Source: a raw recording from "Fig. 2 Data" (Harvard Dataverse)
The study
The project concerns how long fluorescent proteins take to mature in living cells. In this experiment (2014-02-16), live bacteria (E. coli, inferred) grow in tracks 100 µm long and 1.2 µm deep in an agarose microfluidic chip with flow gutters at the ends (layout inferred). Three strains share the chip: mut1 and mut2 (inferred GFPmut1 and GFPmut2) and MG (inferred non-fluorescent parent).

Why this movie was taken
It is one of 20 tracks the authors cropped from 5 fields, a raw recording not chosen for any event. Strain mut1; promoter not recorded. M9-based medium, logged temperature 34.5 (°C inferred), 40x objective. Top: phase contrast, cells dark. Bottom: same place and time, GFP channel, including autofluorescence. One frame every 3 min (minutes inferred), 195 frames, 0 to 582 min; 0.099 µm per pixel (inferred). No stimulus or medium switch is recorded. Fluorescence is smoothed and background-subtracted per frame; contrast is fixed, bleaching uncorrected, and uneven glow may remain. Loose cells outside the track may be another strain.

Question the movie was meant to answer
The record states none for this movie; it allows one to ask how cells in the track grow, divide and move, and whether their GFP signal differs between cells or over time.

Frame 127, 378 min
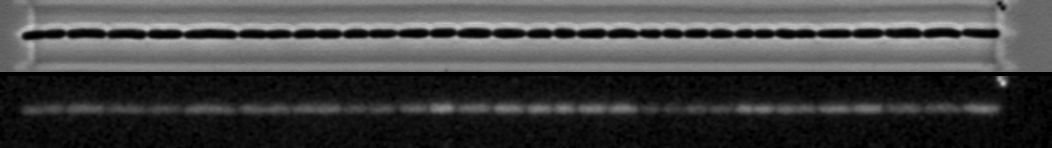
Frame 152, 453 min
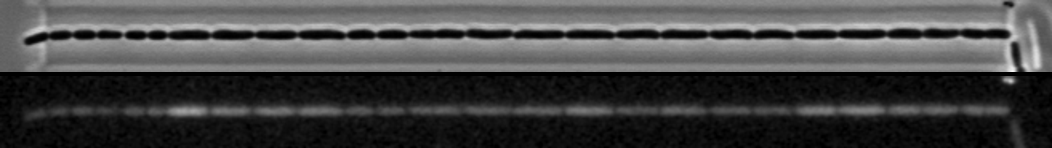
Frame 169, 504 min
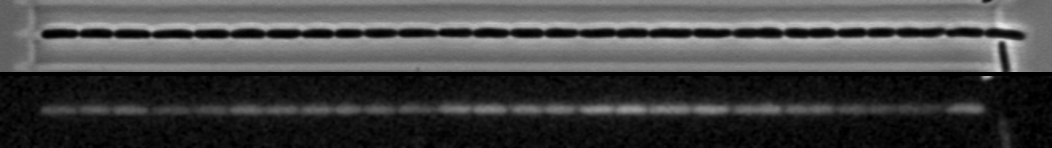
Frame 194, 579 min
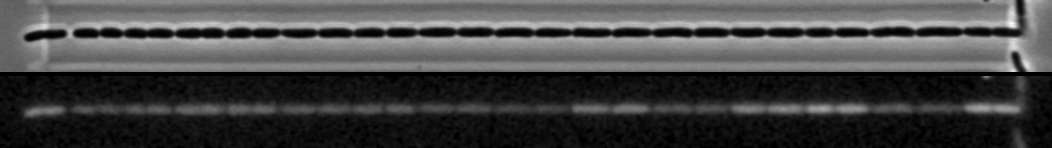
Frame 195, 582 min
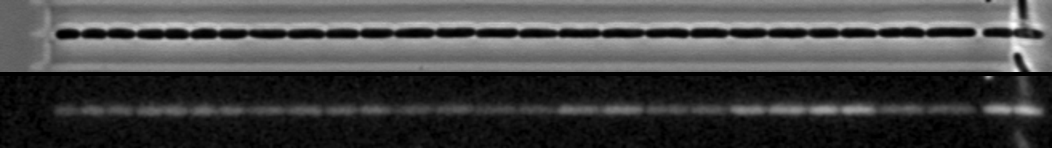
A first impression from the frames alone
GFP level switches up within a lineage and is then held, while sisters diverge within one cycle. Seen: one dim cell doubles its GFP per length by about 525 min. Its family keeps that level while expanding about fivefold and doubling in about 33 min. Nearby, two sisters born dim match until about 549 min, then differ roughly threefold by 567 min although both lengthened similarly. Established: stable GFP is diluted by growth, so a held level needs sustained production. Inference: this resembles a stepwise, heritable change in production rate more than a single burst, which would decay by half per generation. Plasmid copy number or slow promoter switching could do this. The cause is unknown because the promoter and gene location are not recorded.

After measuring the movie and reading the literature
Bright bacterial families: random production pulses, little memory
One dim bacterium and its four descendants did become and stay brighter while sister cells drifted apart, but lineages in four tracks of this GFP strain show production rates that are largely forgotten within one to two divisions, so a long-lasting inherited switch is not needed, though a brief one cannot be ruled out.

What was seen is real. A dim cell at the right end of the track doubles its GFP per length in about 20 minutes after 504 min, and its four descendants stay bright, drifting from about 35 to 43 counts, while length grows 5.5-fold and total GFP 14-fold. Nearby, two sisters born dim reach 47 versus 16 raw counts by 567 min. No focus, saturation or shared brightness change accounts for this. Step-ups occur in 5 of 5 GFP movies and 0 of 447 cycles of the non-fluorescent movie reach such brightness.

The first reader is right that a held level needs continued production. Whether it reflects a stepwise, heritable rate is another matter. Evidence against my own reading comes first. Strictly memoryless bursts fail: sisters share production rate (0.40 to 0.60 in all four mut1 tracks) more than simulated bursts do (0.03 to 0.14), and three of four mut1 tracks show mother-daughter correlation of 0.24 to 0.38. In one track, FOV003-002, memory reaches the grandmother after correction (0.28), and in another, FOV005-002, step-up families hold better than the memoryless model.

Long memory, however, is not supported. Raw grandmother correlations are -0.15 to 0.12, and the rate's autocorrelation is -0.03 to 0.18 by 54 minutes. As a positive control, I simulated a three-fold inherited switch: dwell times of 3 to 5 generations gave grandmother correlations of 0.21 to 0.30, which the same analysis would have seen. Dwell times of 1 to 2 generations gave values close to most tracks. So a brief switch and slow pulses cannot be told apart here. Family A, watched for 1.7 generations, cannot decide it; its production peaked, halved, and pulsed again in one branch.

Counting held families does not discriminate either: 8 of 15 mut1 families kept 90% of their level at 51 minutes, against 32 of 70 in memoryless and 41 of 61 in two-generation simulations. The pooled rates of 1,174 mut1 cycles need no second class (one gamma 1963, two 1968), but brief switching could hide in that shape.

Averaging matters. Stable GFP averages production over about 49 minutes of growth, which makes short pulses look like held levels. Fluorescence smoothing and per-frame background subtraction act on all cells alike and could not give single-lineage changes. The excerpt ends at 582 min, so the final plateau is cut short.

The cause is untested: inherited mRNA, immature GFP, a regulator or plasmid copies are all possible, and gene location was unreadable. Nearest known work is PMC7932692, which reports GFP divergence of E. coli sisters and memory of at most two generations. My conclusion covers these four mut1 tracks and, more weakly, one mut2 track.

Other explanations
1. Inherited switch lasting about 1-2 generations: about 15%. For: simulated 3-fold switching at this dwell gives mother 0.24-0.27, grandmother 0.04-0.06, sisters 0.26-0.33, close to most mut1 tracks and nearer on sisters than memoryless bursts; family A was followed for only about 1.7 generations. It overlaps with slow pulses and cannot be separated here.
2. Long-lived inherited state (3 generations or more), the stronger form of the first reader's idea: about 5%. Against: grandmother correlations near zero in 4 of 4 mut1 tracks raw; FOV003-002 residual 0.28 is the exception.
3. Plasmid copy number or partition: about 8%. Against: the dim sister does not lose level, and sister rates correlate positively. Gene location could not be read and plasmids were not simulated, so not excluded.
4. Growth change: rejected; production and growth correlate -0.14 to 0.07 in mut1.
5. Optical or display artefact: under 2%; cell-specific changes, and removing common mode barely changes sister and mother correlations.

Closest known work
Nearest: PMC7932692 (eLife 2021; passages opened). E. coli sisters imaged every 3 min, generation 34 min; constitutive and lac-promoter GFP starts equal in sisters, diverges within two cell cycles, memory at most 2 generations. Same: organism, timescale, sister divergence, short memory. Differs: plasmid GFP, lactose or LB medium, GFP level compared in pairs. Left as new here: only the split into production-rate correlations for sister, mother and cousin in this dataset.
PMC10359894 (Front Microbiol 2023, Cluzel laboratory; passages opened). Linear E. coli microcolonies with mar-promoter sub-trees of uniform activity over several generations at intermediate inducer. Differs: inducible regulated promoter on a 3-4 copy plasmid, with longer rate memory.
PMC5587725 (passages opened): lineage-to-lineage variability of RNA production in E. coli with induced promoters.
PMC13716390, PMC6297224 (not opened, abstracts): flagellar activity and growth; multi-generation RpoS pulses.

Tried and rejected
Global brightness or focus change, growth change, autofluorescence, separate rate classes. A strictly memoryless burst model was tried and also fails, on sister correlation. Scripts in checks failed on missing imports and were rerun as 25 and 36. Not done: plasmid simulation, two-colour reporter, the remaining tracks of the deposit. Limits: one chip, one day; only 1 main-movie family could be followed to 51 min; FOV005-002 supplies 10 of the 15 followed mut1 families; simulations were matched roughly, not fitted, and the observed tracker losses were not copied into them.

